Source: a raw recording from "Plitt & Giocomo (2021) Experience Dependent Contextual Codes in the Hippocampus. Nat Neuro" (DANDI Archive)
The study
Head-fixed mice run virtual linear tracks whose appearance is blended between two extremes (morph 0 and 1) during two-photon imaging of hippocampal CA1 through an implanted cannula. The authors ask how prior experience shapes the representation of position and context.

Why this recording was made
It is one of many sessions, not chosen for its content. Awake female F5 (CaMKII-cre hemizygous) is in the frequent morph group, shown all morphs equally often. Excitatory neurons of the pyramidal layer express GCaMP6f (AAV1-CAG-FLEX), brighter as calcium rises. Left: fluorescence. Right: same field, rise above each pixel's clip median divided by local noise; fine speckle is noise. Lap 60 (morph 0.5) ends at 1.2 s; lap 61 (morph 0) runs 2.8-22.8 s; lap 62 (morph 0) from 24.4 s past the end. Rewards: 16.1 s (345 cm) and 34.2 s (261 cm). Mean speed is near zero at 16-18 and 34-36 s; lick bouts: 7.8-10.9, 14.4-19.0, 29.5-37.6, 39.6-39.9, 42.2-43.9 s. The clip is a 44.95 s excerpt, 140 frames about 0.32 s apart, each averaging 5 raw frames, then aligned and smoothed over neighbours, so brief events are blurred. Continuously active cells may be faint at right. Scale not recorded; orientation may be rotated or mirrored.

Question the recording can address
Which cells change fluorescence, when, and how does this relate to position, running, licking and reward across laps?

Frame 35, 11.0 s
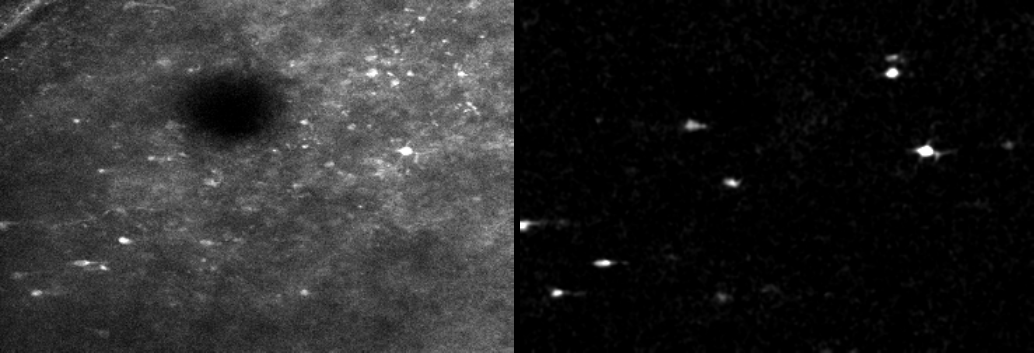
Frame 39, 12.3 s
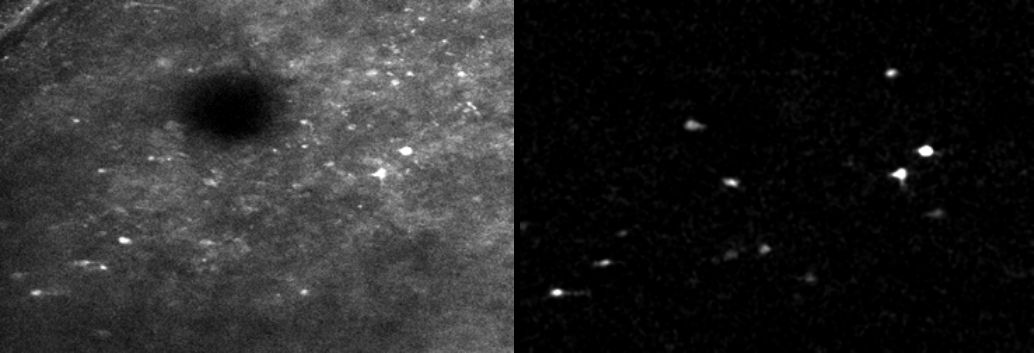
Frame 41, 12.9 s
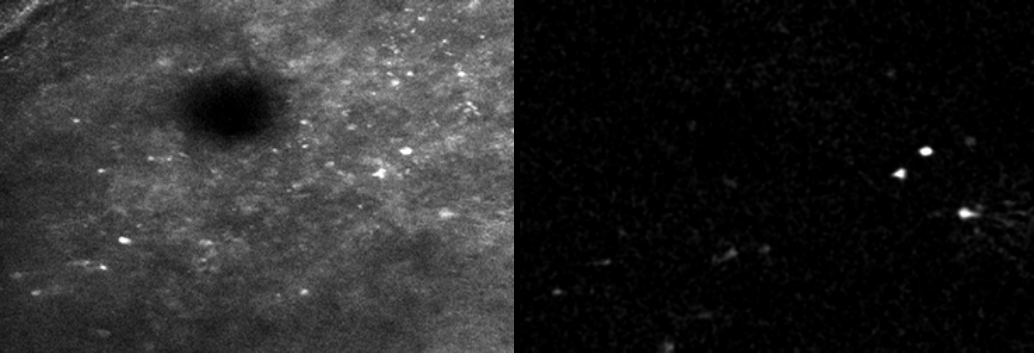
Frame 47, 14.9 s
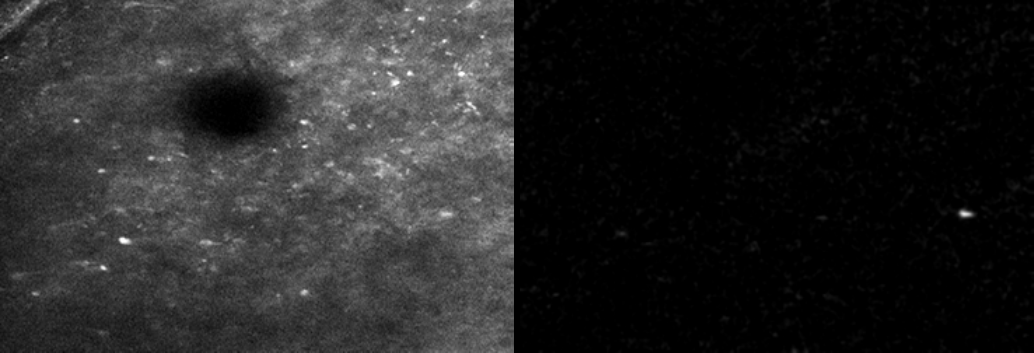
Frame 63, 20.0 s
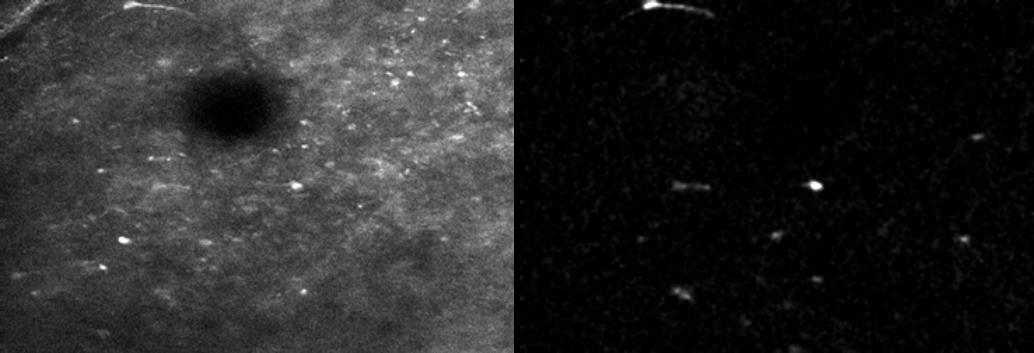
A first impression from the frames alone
Cells on both sides of reward may shift with it, but by less than the reward itself moved. Seen: the fan cell (12.9-15.2 and 33.0-34.6 s) and the lower cell beside the dark patch (11.0-12.6 and 32.0-33.0 s) precede reward in both laps. A compact cell at one site is up at 20.4-21.7 s in lap 61 and again at 43.7 s in lap 62, after reward both times; the notes did not make this match. From positions in the notes it lies near 405-415 cm in lap 61 and, by rough interpolation, near 330-350 cm in lap 62. Reward came 84 cm earlier in lap 62, and the notes put the pre-reward shifts at 30-65 cm. Inference: the local map may be partly pulled toward reward, neither fixed to the track nor fully tied to reward. Two laps cannot separate this from unreliable fields.

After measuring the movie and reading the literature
Three cells' small shifts, not shown reward-driven
Three hippocampal cells fired about 18, 45 and 55 cm earlier along the track on a lap where reward came 84 cm earlier, but the smallest shift is at the limit of measurement, time since the lap began predicts their firing about as well as a pull by reward, and two laps cannot tell these apart.

Hippocampal CA1 cells often mark a place on a track, while some follow reward. The first reader noticed three cells that fired on two laps of one virtual track and seemed to move toward an earlier reward by less than reward moved.

The deciding test, same-morph laps with many reward locations, cannot be run on this clip: it has one such pair of laps. What can be seen is this. All 3 of 3 cells respond in both laps at unchanged image positions, with main events 11-25 robust SD above their surroundings. Their rises moved by 18, 45 and 55 cm while reward moved 84 cm. The two larger shifts are secure. The smallest is not: the position table is good to about 5-15 cm and the temporal smoothing covers 13-27 cm of track. Averaging and excerpting could therefore produce much of the 18 cm, but not the other two. I found no motion or duplicated frames at these events.

The cause is untested. Of 17 sites active in both laps, 6 moved by an intermediate amount, 3 stayed, 3 moved fully and 5 did none of these. One named cell, the lower, has a second field at 341-344 cm that did not move. A pull of 0.75 fits the population best, at corrected p 0.045-0.071, but 0.28-0.50 once the three chosen cells are removed. Seconds since lap start, scored in the same 20 cm window, do somewhat better (8 of 17 sites within 20 cm, against 6 of 17) and about equally for the three cells; a half pull is better for the fan. Lap time is no proven answer: single cells violate it and it fails in F1 and R4, though it does well in F2.

In the 3 other movies with two differently placed rewards, none favours a partial shift: F1 fits the full shift, F2 fixed position about as well as lap time, R4 nothing significant. Those laps differ in morph and mouse, and small pulls are not excluded in F2. A same-morph pair in R2 shows a clear fixed map, so the method can detect one.

The source paper could not be opened. The nearest paper I opened, Qian et al. 2025 (PMC12229891), already reports intermediate shifts of 16-74 cm in 44.9% of reliable place cells when reward moves 90 cm. What remains new is only the lap-by-lap setting, unproven here.

Verdict: shifts secure in 2 of 3 cells, cause undetermined, and most likely (about 0.6, inference) no consistent reward-pull rule.

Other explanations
Shares overlap, because causes may mix. 
1. Lap time or behavioural progress (about 0.35 as main driver). For: best population score in this clip; it also scores well in F2 (z 6.8), where fixed position scores nearly as well (6.2). Against: it fails in F1 (z 0.9) and R4 (z 0.4); sites at (212,253) and (381,173) move from 9.5 to 6.3 s and 9.2 to 16.0 s of lap time; the lower cell's second field moves from 12.8 to 18.9 s at one place. Similar early speed profiles confound time with distance. 
2. Mixed track and reward frames, true partial pull (about 0.25). For: 3 of 3 named cells and 6 of 17 sites move the right way by an intermediate amount; a known class. Against: fractions 0.21-0.66, one unmoved second field, marginal corrected p, 0 of 3 other movies. 
3. Unreliable fields plus selection (about 0.3). For: 17 of 128 overlap, shifts -231 to +128 cm, the pull score falls when the three are removed. Against: strong events, one sign. 
4. Approach, slowing or licking (about 0.1). Low speed precedes both rewards. First lick onset moved only from 208 to 197 cm, so lick onset alone does not predict shifts of 45-55 cm; a later bout in lap 61 starts at 321 cm. Not separable. 
5. Artefact or misidentified neighbour (below 0.03) for the fan and compact shifts; for the lower cell, position error and smoothing could produce much of -18 cm.

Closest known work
Nearest, opened by passages: PMC12229891 (Qian et al. 2025). Same: CA1 calcium imaging in head-fixed mice with reward moved. Of reliable place cells, 24.4% were space-referenced, 30.7% goal-referenced and 44.9% intermediate (16-74 cm for a 90 cm move), attributed mainly to mixed inputs and in part to imperfect stability. The 18-55 cm here lies in that class. Differs: a block switch over many laps on a tactile belt. Left as new: only that reward differs between consecutive laps, which this clip cannot turn into a result. 
PMC12229899 (Sosa, Plitt & Giocomo 2025; opened by passages). Same: VR, CA1, moved reward; reward-relative, track-relative and other remapping, and fields of one cell remapping independently. Differs: hidden zones switched in blocks. 
PMC10712950 (abstract only): hippocampal time and distance coding; rats on a treadmill. 
PMC10651862 (abstract opening only): firing anchored to a moved object; open arena. 
PMC6578660 (Gothard et al. 1996): could not be opened; title known from the Sosa reference list.

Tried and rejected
Population-vector maps: R2 laps 73-74, same morph, gives a clear diagonal as positive control; F5 shows no clear ridge. Event counts and kernels in cm against seconds had windows of unequal width, so lap time was converted to predicted cm and rescored with one window; the ranking held. Time from reward as a common clock: not supported (p 0.19); the compact cell rises 4.6 and 8.8 s after reward. 
Results that limit my reading: F1 prefers the full shift (corrected p 0.083 by onset, 0.024 by peak), but 0.75 also scores z 2.4 by peak. F2 scores 0.25 almost as high as 0 (z 6.0 against 6.3), so a small pull is not excluded. R4's best slope is -0.25, away from reward, and not significant (0.086-0.096). In F5_315, with one reward, neither fixed position (p 0.09) nor lap time (p 0.06) reaches significance, so F5 fields are unreliable or morph-dependent even without a reward comparison. 
Following cells into rec_15970315 failed: registration 0.060 against 0.058 and 0.065 for controls. Searches gave no lap-by-lap partial pull.

